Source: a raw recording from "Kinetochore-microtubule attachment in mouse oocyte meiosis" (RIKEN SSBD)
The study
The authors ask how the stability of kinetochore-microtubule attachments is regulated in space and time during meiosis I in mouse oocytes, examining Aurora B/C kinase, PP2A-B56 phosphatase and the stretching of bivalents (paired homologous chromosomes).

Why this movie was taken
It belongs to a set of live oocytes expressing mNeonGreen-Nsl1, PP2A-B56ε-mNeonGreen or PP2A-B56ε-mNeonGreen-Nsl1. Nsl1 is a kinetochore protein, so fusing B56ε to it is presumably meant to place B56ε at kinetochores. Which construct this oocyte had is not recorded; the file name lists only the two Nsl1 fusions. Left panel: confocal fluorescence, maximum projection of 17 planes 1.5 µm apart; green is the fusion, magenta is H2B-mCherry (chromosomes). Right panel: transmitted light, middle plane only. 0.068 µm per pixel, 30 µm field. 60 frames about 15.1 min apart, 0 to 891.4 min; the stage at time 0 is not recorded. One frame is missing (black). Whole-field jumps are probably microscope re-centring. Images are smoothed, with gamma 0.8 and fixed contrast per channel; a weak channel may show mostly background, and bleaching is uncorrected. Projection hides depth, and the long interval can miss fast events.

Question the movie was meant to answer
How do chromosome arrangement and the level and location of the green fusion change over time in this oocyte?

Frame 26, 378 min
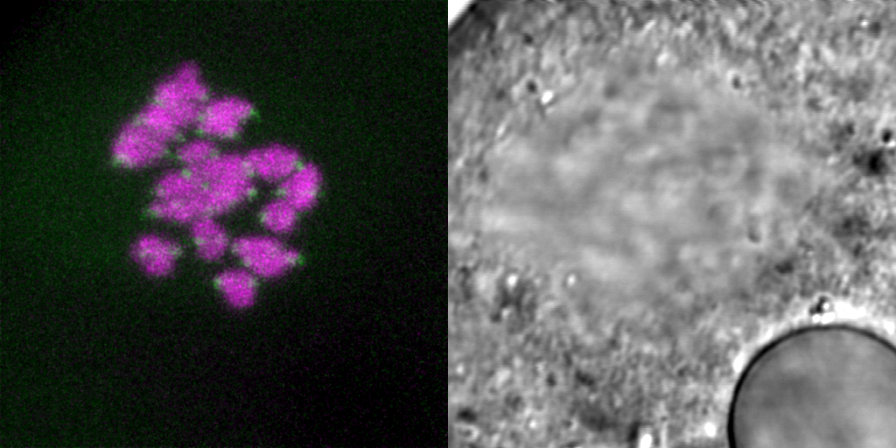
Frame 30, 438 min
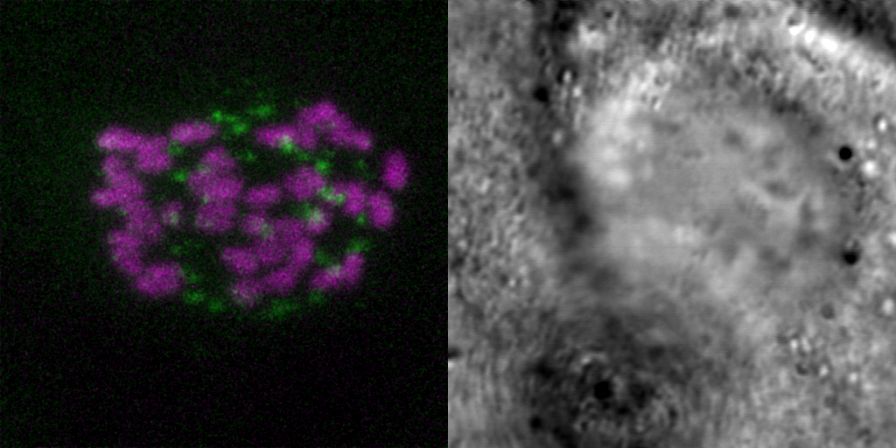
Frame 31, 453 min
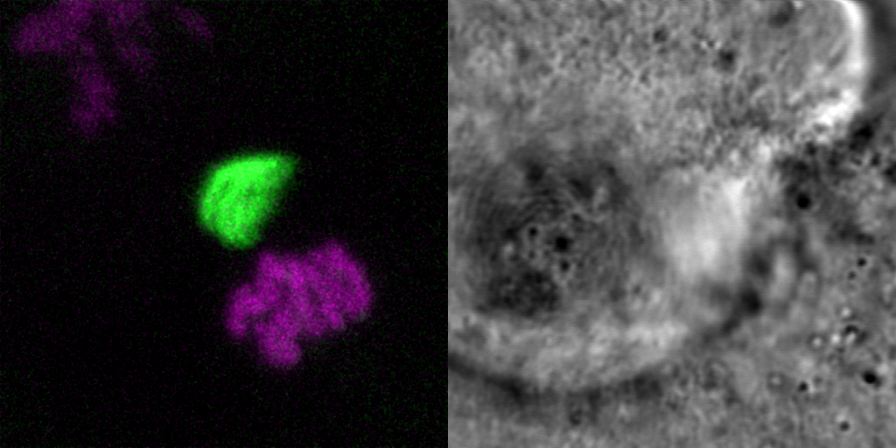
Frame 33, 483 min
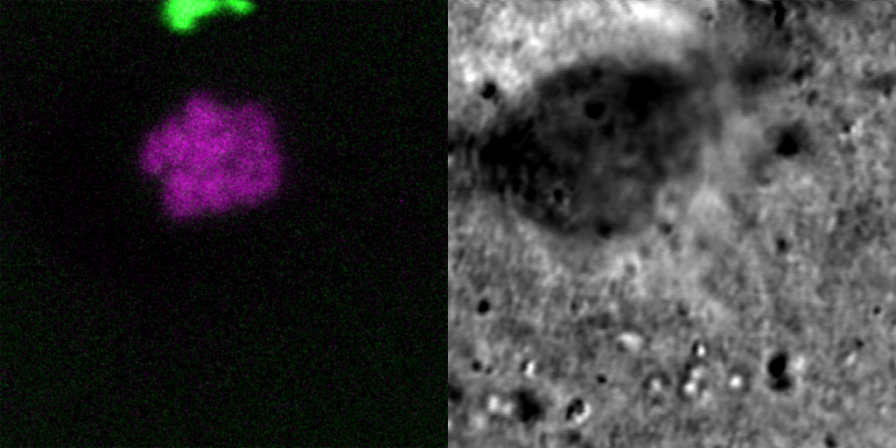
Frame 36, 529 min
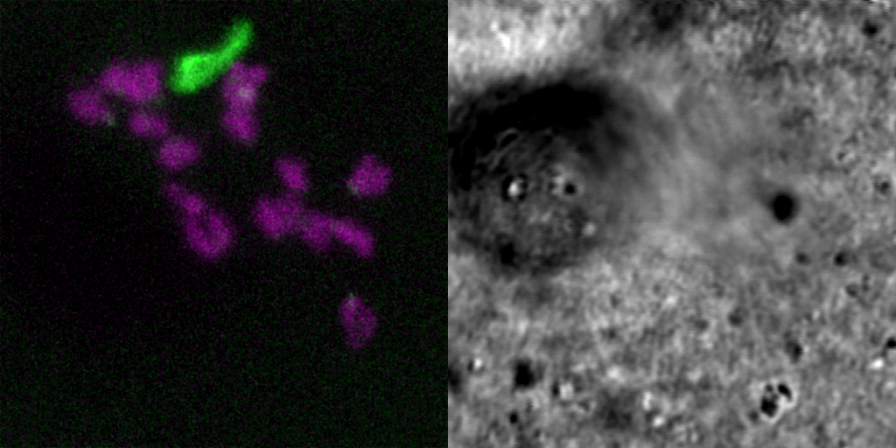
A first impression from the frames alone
Fusion leaves kinetochores as many discrete off-chromatin clusters, which become one midzone body within about 15 min. The frames show paired spots at bivalent ends at 423 min, scattered off-chromatin clusters in a loose ring at 438 min, and one dense streaked body at 453 min. Established: in C. elegans oocytes, ring complexes carrying segregation regulators are left between parting chromosomes at anaphase. Inference: the 438 min clusters could be material left at each bivalent's former equator and then swept together, or tips of microtubule bundles recruiting cytoplasmic protein. The first option would be a ring-complex-like stage in a mammalian oocyte. One frame cannot decide, and the oblique view hides where each cluster sits.

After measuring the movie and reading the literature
Tagged phosphatase gathers between separating egg chromosomes
In three of four mouse egg movies a bright green body forms between the chromosomes as they separate, and in one of them many small green spots clearly come first, which fits a tagged phosphatase collecting at the spindle's middle, although the microtubules were not imaged and the tag was not recorded.

The tests that would settle the cause could not be run: no microtubule or midzone marker, no z-planes, about one frame per oocyte at this stage, and no record of the construct. What follows separates what is seen from what is inferred.

Seen: as homologous chromosomes part, a bright green body appears between them in 3 of 4 movies. The fourth, L8, shows none, but its midzone may leave the field, and a late unidentified fragment near the edge keeps this open. Discrete off-chromatin spots precede the body clearly in 1 of 4 movies, the main one: 13 at a strict threshold, 28 at a looser one, against 2 and 14 detections in the inverted image, where the frame before gave 0 and 1. L19 frame 24 shows them tentatively (7 against 3 inverted; 12 against 34 at the looser threshold). L21 frame 21 does not. 'Leaves kinetochores as clusters' goes too far, since 22-31 spots remain on chromatin.

Are the spots swept into the body? In the main movie the body holds at least eight times the discrete chromatin-spot signal, so those spots alone cannot supply it. But this is not general: 2.3 times in L19, about 1.0 in L21's first body frame, rising to 2.6. Kinetochore signal also more than halves in both as the body appears, though L8 dims too with no body in view. In the main movie the total green around chromatin, diffuse signal included, about equals the body. The source of the body, distant cytoplasm or local diffuse pool, is therefore untested.

Could processing have made this? Maximum projection could put kinetochores off chromatin: L8 gives 5-9 such false spots before separation. It could also make a shell look like a ring, and the chromatin-free gap is itself ring-like. Smoothing, gamma and saturation make intensities approximate. None readily explains a saturated body in the gap, or spots more than 0.7 µm from chromatin (17 of 28).

Best explanation, inferred (0.77): a B56ε-containing fusion loads onto midzone bundles that then compact. A review describes handover from BubR1 at kinetochores to KIF4A at the central spindle, and PRC1 is known at this midzone. The nearest result opened is B56 moving to the central spindle in worm oocytes (PMC7787666). What is left as new is a mouse example, if the fusion contains B56ε, with a spot stage clear in one oocyte. The ring-complex reading stays unlikely (0.06): no equatorial pool is visible beforehand and the count cannot be matched to 20 bivalents.

The source paper, identified as Yoshida, Kaido and Kitajima 2015, could not be read, so whether Figure S5E shows this is unknown.

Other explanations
(1) Material released from kinetochores or nearby chromatin supplies the body. Against: at least 8-fold shortfall of discrete spots in the main movie and 2.3-fold in L19, and spots remaining on kinetochores in L19 and L21. For: about 1.0-fold in L21 frame 22, kinetochore dimming at the same time, and a diffuse chromatin-region total equal to the body in the main movie. Main source: 0.10. (2) Ring-complex-like remnants at each bivalent's former equator. Against: no mid-bivalent population is visible before anaphase, green being at bivalent ends, and the count (13 to 28 by threshold) cannot be matched to 20. For: discrete spots between parting homologues, and worm B56 passes from midbivalent to central spindle. A dim equatorial pool is not excluded. 0.07. (3) Spots are kinetochores or poles displaced in projection. For: L8 gives 5-9 false off-chromatin spots before separation, and depth is lost. Against: 0-2 in the main movie's frames 26-29, and 17 of 28 spots at frame 30 more than 0.7 µm off chromatin. All spots: 0.04. (4) Noise or display. Against in the main movie: inverted control 2 against 35; not excluded for individual L19 spots. 0.01 for the main movie. Remaining 0.01: other.

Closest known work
Nearest opened: PMC7787666 (passages): in C. elegans oocytes B56 subunits (PPTR-1, PPTR-2) and the PP2A scaffold move from midbivalent and kinetochores to the central spindle in anaphase I. Same division, protein family and destination; differs in species and in its visible midbivalent pool. Left as new: the mouse oocyte example, if the fusion does contain B56ε, and an early many-spot stage (1 of 4 clear, 1 of 4 tentative). PMC12357305 (opened, passages): review stating that BubR1 may hold PP2A-B56 at kinetochores until anaphase and KIF4A then redirect it to the central spindle; general, not mouse oocytes. PMC7108865 (opened, passages): cites Bastos et al. 2014 for a KIF4A-PP2A-B56 complex at the anaphase central spindle; mitotic cells. Bastos 2014 was not found or read. PMC7253481 (opened, passages): PRC1 at the mouse oocyte anaphase I midzone; same cell and place, different protein. PMC7072534 (opened, passages): mouse oocyte PP2A-B56 review; it speculates on an anaphase I role, with no midzone localisation in the passages read.

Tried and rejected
Counting spots against 20 bivalents: 13 or 28 by threshold, so uninformative. Ring shape as evidence: the chromatin-free gap is equally ring-like. Kinetochore signal being undiminished in L19 and L21: rejected, since it more than halves by the first body frame. The 8-fold excess as a general rule: rejected (about 1.0-2.6-fold in L19 and L21). An adaptive noise threshold failed in L8, where clipped background gave dozens of false spots; fixed thresholds replaced it. The 'bodies' segmented in L8 frames 37-39 (1.4-2.9 µm2) sit at the chromosome mass and look like clustered kinetochores; a small bright fragment near the field edge at frames 37-38 is unidentified and could be a midbody remnant, which would weaken L8 as a negative. Two time-course scripts returned nothing; a simpler one worked, but its dips in L19 frames 12 and 23 are out of line with neighbouring frames, so it is noisy. The last literature search was refused, none being left.

